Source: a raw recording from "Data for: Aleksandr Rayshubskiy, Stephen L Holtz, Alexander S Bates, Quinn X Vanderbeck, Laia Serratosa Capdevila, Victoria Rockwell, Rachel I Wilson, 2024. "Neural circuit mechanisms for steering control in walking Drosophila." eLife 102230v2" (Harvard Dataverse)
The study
The paper concerns neural circuits that control steering in walking Drosophila. This collection holds 177 two-photon trials of the central complex from four experimental and four control flies. It was apparently made to test how puffs meant to activate P-EN1 neurons, through the ATP-gated channel P2X2, affect E-PG compass neurons.

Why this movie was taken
It is one control trial, with P2X2 but no P-EN1 driver (inferred from file labels), in a living fly inferred to be tethered on a ball. Top: green is channel 1, inferred GCaMP6f in E-PG neurons (brighter when calcium rises); magenta is the red detector, source unknown. Bottom: green dF/F of the same field, black-red-yellow-white for 0 to 2.6, relative to each pixel's 20th percentile. 250 frames, 0.242 s each, cover 60.5 s. Inferred puffs: 1.5, 7.2, 16.0, 21.5, 27.3, 33.1, 39.3, 45.1, 50.8 and 56.7 s; substance (presumably ATP), dose and site are unrecorded. Each frame averages 3 volumes of 16 planes, so depths overlap. Frames are smoothed, without motion correction, so brain movement can alter dF/F. Neuropil, orientation and scale are not given; walking is not shown.

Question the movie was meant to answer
Without a P-EN1 driver, does the calcium signal in compass neurons change in level or position over the trial, and is any change related to the puffs?

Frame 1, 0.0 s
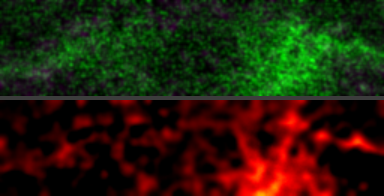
E-PG neurons are the fly's compass cells. In other work, each takes input in one wedge of the ellipsoid body and sends its axon to a glomerulus of the protocerebral bridge and to the gall. Recurrent excitation and broad inhibition confine their activity to a "bump" that tracks heading, usually seen as one peak around the ellipsoid body and one in each half of the bridge. P-EN neurons receive E-PG output in the bridge, combine it with turning signals and project back to the ellipsoid body with an offset, pushing the bump round as the fly turns.

The experiment puffs presumed ATP to open P2X2 channels in P-EN1 cells. This control lacks the driver, so P-EN1 should have little or no P2X2; a puff-locked change would suggest leaky expression, a direct ATP effect, or mechanical disturbance.

Before the first puff, E-PG calcium is already uneven. GCaMP is brightest in one broad patch of neuropil, where dF/F also peaks, with a thin active strand beside it, while neurites across the dim gap are only weakly and patchily raised. This is probably ongoing heading-related activity, but one frame cannot establish a bump, and the neuropil is unidentified.

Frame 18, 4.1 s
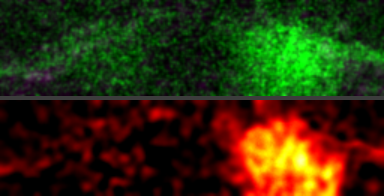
The E-PG group supplying the bright patch is already fluctuating before any puff, then becomes much more active while its neighbours do not. Patch calcium rises by 0.2 s, dips by 1.0 s and recovers before the 1.5 s puff, with the emphasis moving from the lower margin to the upper part of the patch. From about 3 s it climbs steeply, and by 4.1 s dF/F has more than doubled and fills a sharply bounded territory, while the dim gap and opposite arm stay low. This supports the earlier suggestion of a bump: recurrent excitation would raise one group of cells while shared inhibition holds down the rest. The early change of emphasis could be a small heading shift between neighbouring cells; the surge itself fills the patch without travelling on.

The steep rise begins well over a second after the puff, with no immediate jump at 1.9 s. Direct P2X2 opening should act faster, so the delay argues against it, though one puff cannot exclude an indirect effect. Walking or turning is a plausible cause, since bump amplitude grows with turning speed and in more active flies (PMC5440168). The brain settles slightly during the surge, but so small a shift cannot more than double the signal in one patch.

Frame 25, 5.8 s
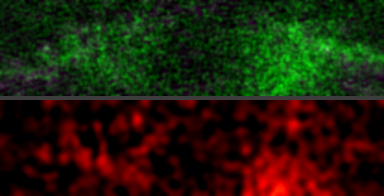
The E-PG cells that had just been strongly active fall back almost to baseline, with no puff to prompt it: the last came at 1.5 s and the next is due at 7.2 s. Their calcium stays high until about 4.6 s, starts down by 4.9 s and collapses by 5.8 s, leaving a weak remnant at the lower margin of the patch. GCaMP6f itself takes a few tenths of a second to decay, so firing probably dropped faster than the signal shows.

Either the bump weakened in place, perhaps as walking slowed, or it moved to wedges outside the field. The remnant at the cropped margin fits a departure, but no peak is seen travelling. The opposite arm is slightly raised at 5.8 s, too little and too late to call a jump. The neurites hold their position, so brain movement is unlikely. The patch still outshines its surroundings at low dF/F, so part of its brightness reflects denser or more strongly labelled neurites or a higher resting level.

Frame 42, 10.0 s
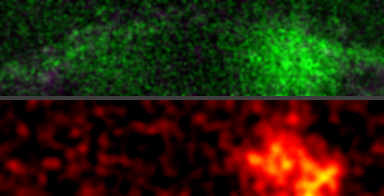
The same group of E-PG cells regains strong activity after a quiet spell. At 6.6 s, calcium is modestly raised along the patch's upper edge toward the gap, rather than at the lower margin as at 5.8 s, so the cells did not simply fall silent. This could be a weakened bump shifting between neighbouring cells, or a brief depth shift of the brain. By 7.8 s no peak stands out. A small focus appears at 8.5 s, spreads through the patch by 9.2 s and intensifies sharply by 10.0 s, strongest in its lower part away from the gap. The opposite arm stays low, consistent with broad inhibition confining the recovered activity.

The 7.2 s puff brings no immediate rise; calcium is lowest just afterward. Yet the recovery, like the first surge, builds between one and three seconds after a puff. That still argues against direct P2X2 opening in these cells, but makes a slower, indirect effect, perhaps a behavioural reaction to the puff, harder to dismiss. Two coincidences with ongoing fluctuations remain possible.

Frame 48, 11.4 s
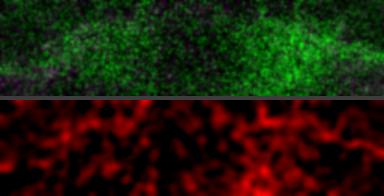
The E-PG group loses its activity again, about four seconds after the last puff and well before the next at 16.0 s, so no puff coincides with the shutdown. Calcium peaks at 10.2 s, eases by 10.4 s, then falls across the whole territory, reaching a low, patchy level by 11.2 s. The corner farthest from the gap stays high slightly longer, and a thin neurite rising from the patch is active through the peak and early fall, but no peak travels out of the patch. Since GCaMP6f decay smooths the fall, firing probably dropped quite abruptly just after the peak.

Fading in place favours a weakening bump, perhaps as walking slowed, though a fast jump to wedges outside the field would look similar. The faint lines along the adjoining strand and the top of both arms at 11.4 s appear as the brain shifts slightly, and the opposite arm's overall calcium does not rise, so they do not show where activity went.

Both surges peak roughly three seconds after a puff and then collapse, so a slow puff-related response remains possible. The longer puff-free stretch to 16.0 s offers a test: a new surge within it would favour spontaneous or behaviour-driven fluctuation.

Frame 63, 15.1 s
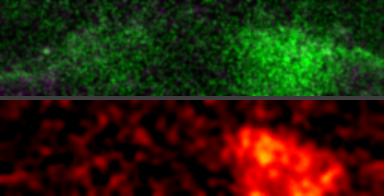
The same E-PG group surges again, this time without a puff to set it off: 15.1 s is almost eight seconds after the last puff and nearly a second before the next is due at 16.0 s. That meets the test set earlier. These cells can reach high activity on their own or with behaviour, so the two earlier three-second delays look more like coincidence, provided the inferred puff times are right.

Before the surge the cells hover at low activity. Calcium rises modestly in the patch by 12.6 s, is mostly in its lower corner away from the gap at 13.1 s, spreads thinly by 13.8 s and nearly vanishes by 14.6 s. Half a second later the whole territory is active, with no peak seen travelling in. This suggests a bump re-forming in place, or jumping in from unseen wedges, probably as the fly moved. The opposite arm stays low, again consistent with shared inhibition and against whole-brain movement.

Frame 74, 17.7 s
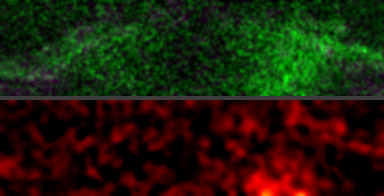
The active E-PG cells change over these two seconds, as activity withdraws from the upper part of the patch toward its lower margin. Activity in the upper part already eases by 15.8 s while the lower margin strengthens, so the redistribution begins before the 16.0 s puff. The lower margin then peaks at about 16.3 s, just after the puff, with a brief partial recovery above it; the upper part collapses by 16.5 s and the active zone narrows stepwise to a modest remnant at 17.7 s. Simple fading would not raise the lower part as the upper part falls, so this is the clearest hint yet of a bump shifting between neighbouring cells and partly leaving the field, probably as the fly turned.

A thin neurite running up from the patch is active from about 16.3 to 17.5 s, though not at 15.6 s when the upper patch was bright. It was also active late in the first two bursts, so it probably belongs to cells of the lower patch. A depth shift could also reveal it, although the main arms hold position.

The puff may have contributed to the brief peak, but calcium was already climbing at the lower margin and the puff brings no lasting rise.

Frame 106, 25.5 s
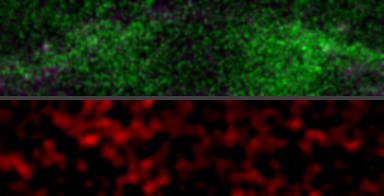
The E-PG group settles into its longest spell without a surge so far, and the puff at 21.5 s does not end it. The remnant at the lower margin has faded by 19.0 s. Weak activity returns there from about 19.6 to 20.8 s, without a puff, and subsides before 21.5 s. The patch then stays weakly and patchily raised across the puff and through 24.0 s, before dropping near its baseline by 24.3 s, with brief weak flickers afterward.

Calcium is low about three seconds after both the 16.0 s and 21.5 s puffs, when the first two surges peaked. This further weakens the idea of a consistent delayed puff response. The drop after 24.0 s might be delayed suppression, but similar falls occurred without a nearby puff.

The opposite arm only looks active at 24.3 and 25.5 s because the patch is so low; its own calcium hardly changes, and the brain shifts slightly at the later time. No relocated bump is evident. A weak bump in a resting fly, or one outside the field, would explain the quiet.

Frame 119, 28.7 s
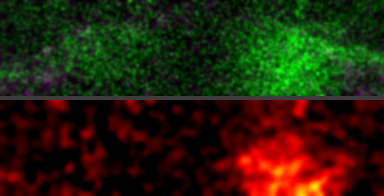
The E-PG group ends its quiet spell, and this time the rise starts with a puff. Calcium is low and patchy at 26.5 and 27.2 s. At 27.5 s, within about a quarter of a second of the 27.3 s puff, the upper patch briefly lights up; by 27.7 s the weaker signal has moved to the lower patch, where it holds near 28.2 s and then climbs steeply by 28.7 s. The opposite arm stays low, so activity is again confined to one group, as expected of a bump under shared inhibition. The change of place at the start could be the bump shifting between neighbouring cells.

This timing is fast enough for a direct puff effect, although the brain also moves slightly around the puff and the main surge comes a second later. The 21.5 s puff brought nothing, and one surge arose at 15.1 s without a puff. A chance coincidence or a behavioural reaction to the puff therefore remains more likely than leaky P2X2.

The surge is strongest toward the lower margin, and a short neurite segment above the patch is active again at 28.7 s. Its earlier appearances also accompanied lower-margin activity, which supports its belonging to those cells, though a depth shift remains possible.

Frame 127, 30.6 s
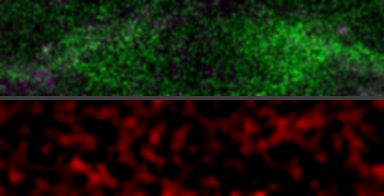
The E-PG group ends its burst within about two seconds, with no puff to stop it: the last came at 27.3 s and the next is due at 33.1 s. Calcium is highest at 28.7 to 28.9 s and eases at the lower margin by 29.2 to 29.6 s. At 29.9 s activity briefly extends back up through the patch, then drops sharply after 30.4 s and is near baseline at 30.6 s. That upward spread could be a weakening bump sliding toward neighbouring cells, but the brain also shifts slightly upward then, so movement may account for it. The opposite arm is not clearly raised, so nothing shows where activity went.

This burst peaked about 1.5 s after its puff, versus about three for the first two surges, so any puff response lacks a fixed delay. The neurite above the patch dims at 28.9 s but is distinct again at 29.2 s and stays partly active until the burst fades, in keeping with its belonging to the lower-patch cells.

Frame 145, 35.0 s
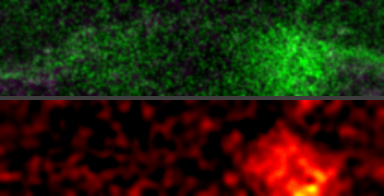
The E-PG group regains modest activity, loses it briefly, then surges. From 31.3 to 32.6 s calcium is slightly raised in the patch and increasingly toward its lower margin, so the cells were partly re-engaged without a puff. It is already falling by 32.8 and 33.0 s, just before the 33.1 s puff, and most of the patch is at baseline by 33.5 s. Weak activity returns low in the patch by 34.3 s and grows steeply by 35.0 s, strongest at the lower margin, while the opposite arm stays low, as expected of a confined bump.

A delayed rise out of a trough does not resemble direct P2X2 excitation. The trough began before the puff, so the puff did not start it; a brief bump shift or loss of drive is more likely, and the brain holds still throughout. Surges have now followed four of six puffs within about three seconds, while at the 16.0 s puff the cells were already active. An indirect, perhaps behavioural, effect therefore remains plausible, though the 15.1 s surge shows a puff is unnecessary.

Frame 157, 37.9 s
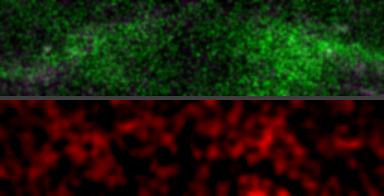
The E-PG group holds its burst for about a second and then shuts down, again with no puff to stop it: the last came at 33.1 s and the next is due at 39.3 s. Calcium stays on a plateau from 35.0 to 36.0 s, always strongest at the lower margin, and falls over the following second to a low level by 36.9 s. Weak activity then shifts upward by 37.4 s and breaks into patches by 37.9 s, perhaps a fading bump sliding between neighbouring cells.

The plateau spans roughly two to three seconds after the puff, near the timing of the first two surges, so an indirect response stays plausible but unproven.

The neurite above the patch is active during this burst and weakens with it, again linking it to these cells. The opposite arm sits at its usual low level at 37.9 s, only marginally above its level during the burst. A small release from shared inhibition could explain that, but noise could too, and no relocated bump is evident.

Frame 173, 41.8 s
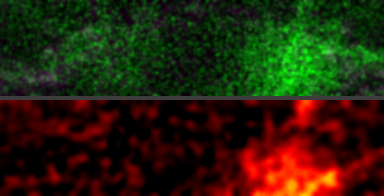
The E-PG group surges again after a puff, following a lull. Calcium is weakly and diffusely raised at 38.6 and 39.1 s, then near baseline in both the patch and the opposite arm at 39.8 s, about half a second after the 39.3 s puff. The difference is within the fluctuations of the lull, so it is not clearly a puff effect. Slight activity returns at the lower margin by 40.6 s, rises steeply by 41.1 s and strengthens there by 41.8 s, while the opposite arm stays low, as expected of a confined bump.

The delayed rise resembles the 33.1 s sequence and again does not look like direct P2X2 excitation. Surges have now followed five of seven puffs, and of the other two one found the cells already active. An indirect response, perhaps puff-evoked walking, gains support, but three-second windows cover half the trial so far, so chance remains possible.

The neurite above the patch brightens clearly only by 41.8 s, again accompanying strong lower-margin activity.

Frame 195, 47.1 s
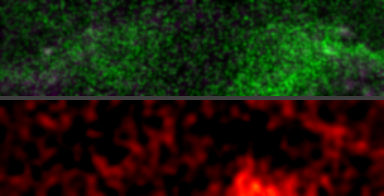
The E-PG group sustains its longest burst so far, about five seconds, and ends it with a whole-patch peak just after a puff before activity shifts to the lower margin. Calcium eases from the 41.8 s peak but stays moderate through 44.5 s, mostly in the lower part, so a surge need not collapse within about two seconds as most earlier ones did. Persistent drive, perhaps from continued walking, could hold a bump this way.

The 45.1 s puff finds the cells active. By 45.4 s activity concentrates in the upper, gap-facing part; at 45.7 to 45.9 s it fills the patch at the strongest level of this burst; and by 46.4 s the upper part has collapsed, leaving the lower margin active and narrower by 47.1 s. The peak may reflect a puff-evoked walking bout or turn, but the cells were already active, so it cannot count as an evoked surge, and a slight upward brain shift at 45.9 to 46.4 s may add to it.

The brain is back in place by 47.1 s, yet activity remains low in the patch and the adjoining strand stays bright. That favours a real shift of the bump toward lower wedges, whose axons may run in the strand, although a depth shift is not excluded. The opposite arm shows no matching peak.

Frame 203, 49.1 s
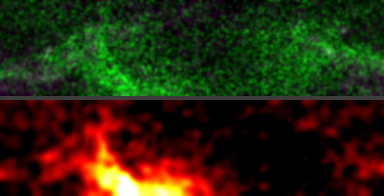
The E-PG population switches which cells are active: the familiar group shuts off as cells of the opposite arm ignite, the clearest relocation of activity in this trial. Calcium stays moderate low in the patch and slightly strengthens at 48.4 and 48.6 s, then by 48.8 s is near baseline there while a weak, broad rise appears along the lower margin of the opposite arm and into the gap. By 49.1 s that new territory is intensely active, with a thin neurite rising from it. Such an exchange fits a bump held single by shared inhibition, probably moved by a fast turn. No peak crosses the visible gap, so it jumped or travelled below the field.

The familiar patch now falls about a fifth below its typical level in earlier quiet spells. Those lulls were therefore probably a weak bump kept in place, whereas this is a true departure in which the abandoned cells are suppressed. Both arms hold position and the adjoining strand does not dim, so brain movement is unlikely to explain the loss. One active side at a time fits the ellipsoid body better than paired bridge peaks. The switch comes almost four seconds after the 45.1 s puff and before the next, so neither is an obvious trigger.

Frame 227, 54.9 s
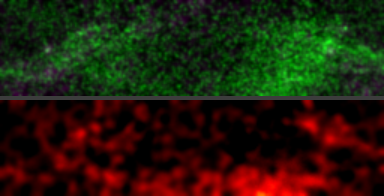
The E-PG bump rotates into the opposite arm, stays about two seconds, then returns along the lower edge toward the familiar group. Activity first lies along the arm's lower margin and beneath the gap, climbs through the whole arm by 50.1 s and becomes compact by 51.0 s, leaving the gap behind. The familiar patch stays below its earlier quiet level, as shared inhibition would predict. From 52.5 s the bump weakens and slides back: along the arm's lower margin at 53.0 s, beneath the gap from about 53.5 to 54.4 s, and beneath the familiar patch at 54.9 s.

This ordered passage in both directions is the best evidence yet of a travelling bump, probably following turns. The earlier handover therefore needs no jump, since a route seems to run along the lower edge, partly outside the field. Ellipsoid body wedges fit this well. The brain shifts upward between about 53.5 and 54.4 s, which lights the outlines of both arms and the strand and may bring more of the lower wedges into view, but it cannot produce the orderly sideways progression.

The 50.8 s puff arrived when the arm was already strongly active, so it did not start this burst. The return begins almost two seconds later, without a clear trigger.

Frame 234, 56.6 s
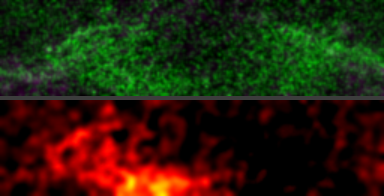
The E-PG population reverses course: the bump that had begun to return to the familiar group grows briefly at that group's lower margin, then gives way to the opposite arm again. Calcium beneath the patch becomes stronger and more compact through 55.4 s, while the opposite arm is at its lowest since the first handover. At 55.6 s weak activity spreads along the whole lower edge between the two. By 55.9 s the patch is at baseline, while weak, broad activity runs from the opposite arm's lower part to beneath the gap. This intensifies along the lower margin and climbs into the arm by 56.6 s.

The exchange repeats the 48.8 s handover, supporting one mobile bump kept single by shared inhibition, probably driven by a turn back. The broad intermediate state favours a fast sweep along the lower edge, although one group fading as another rises would look similar. So rapid a drop also approaches GCaMP6f's decay limit, but the brain barely moves and the arm keeps growing, so movement is a poor explanation.

The handover comes about five seconds after the 50.8 s puff and before the one due at 56.7 s, so relocation needs no puff.

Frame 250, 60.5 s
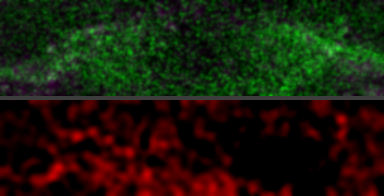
The E-PG bump stays in the opposite arm for about another second, then fades over two to three seconds. Calcium remains strongest along the arm's lower margin through 57.8 s, extending beneath the gap, then weakens by 58.6 s. The arm's upper part loses its activity first, and the remnant at the lower margin is only weak and diffuse by 60.5 s. The familiar patch stays well below its earlier quiet level throughout, so no return is seen and its cells remain suppressed even as the visible bump weakens. Either the bump weakened, perhaps as walking slowed, or it slid below the field.

The 56.7 s puff found the arm already active and brought no clear jump.

Over the trial, E-PG activity changed in both level and position without a P-EN1 driver. Surges followed five of the six puffs that found no strong activity in view, so an indirect response remains possible. The 15.1 s surge and both handovers show that puffs are not required, and no consistent, immediate excitation suggests direct P2X2 opening.

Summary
E-PG compass neurons hold heading as a bump: in other work, recurrent excitation sustains one active group, broad inhibition quiets the rest, and turning signals move it. Here GCaMP reports such confined activity, probably in the ellipsoid body, though neuropil and behaviour are not recorded. One group surged at about 4, 10, 15, 29, 35 and 42 s, while the opposite arm stayed low. Most surges collapsed within about two seconds, but the one at 42 s lasted about five and was followed by lower-margin activity until 48.6 s. Between surges the group usually kept calcium above the floor it reached later, so most lulls look like a weak bump in place, the longest from about 19 to 27 s. Activity also shifted within the patch, notably at 0.0–1.7, 15.8–17.7 and 45.2–47.1 s.

At 48.8–49.1 s the opposite arm became active as the familiar group shut off. Activity settled compactly in that arm by 51.0 s, slid along the lower margin toward the familiar group by 54.9 s, returned to the opposite arm by 56.6 s and faded by 60.5 s. This fits one mobile bump, probably driven by turns.

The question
Partly answered. Without the P-EN1 driver, E-PG calcium clearly changed in level (0.0–4.1, 10.0–11.4, 28.7–30.6 s) and position (48.8–49.1, 53.0–56.6 s). Calcium in the familiar group was not raised in the first second after puffs, whereas in one trial with P2X2 in P-EN1 neurons every puff was followed within about a second by strong activity. This argues against direct P2X2 excitation here. A slower effect remains unresolved: surges followed five of six puffs that found no strong activity in view, mostly peaking one and a half to three seconds later, but shifting the puff times around the trial gave as strong an association about one time in eleven. The 21.5 s puff brought no surge, and the 15.1 s surge and both handovers came just before a puff or long after the last one, so puffs are not required. A control trial with no puff logged shows similar surges and shifts. Puff times are inferred, walking is not shown and this is one trial.

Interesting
1. The familiar group appears suppressed while the bump is elsewhere. After 49 s its GCaMP falls to about three quarters of its level in the 19–27 s lull. The opposite arm's steady baseline before the handover and the persistent adjoining strand argue against bleaching or sideways movement. Confidence is moderate: loss of residual activity without active inhibition, or a depth shift, could contribute. Voltage imaging, or silencing ring neurons, could test inhibition.

2. The neurite above the patch was active in most bursts and followed the patch's lower part more closely than its upper part (correlation about 0.7 versus 0.35). It probably belongs to the lower wedges, and might report bump position where those wedges leave the field. Confidence is moderate, since depth shifts could also reveal it. Single-cell labelling would test this.

3. Activity travelled along the lower margin at 53.0–54.9 s, yet both handovers took only about half a second. At 55.6 s weak activity spanned both territories, which favours a fast sweep over a jump. Confidence is moderate for relocation, low for the mechanism. Faster imaging of the whole ellipsoid body with ball tracking would distinguish them.

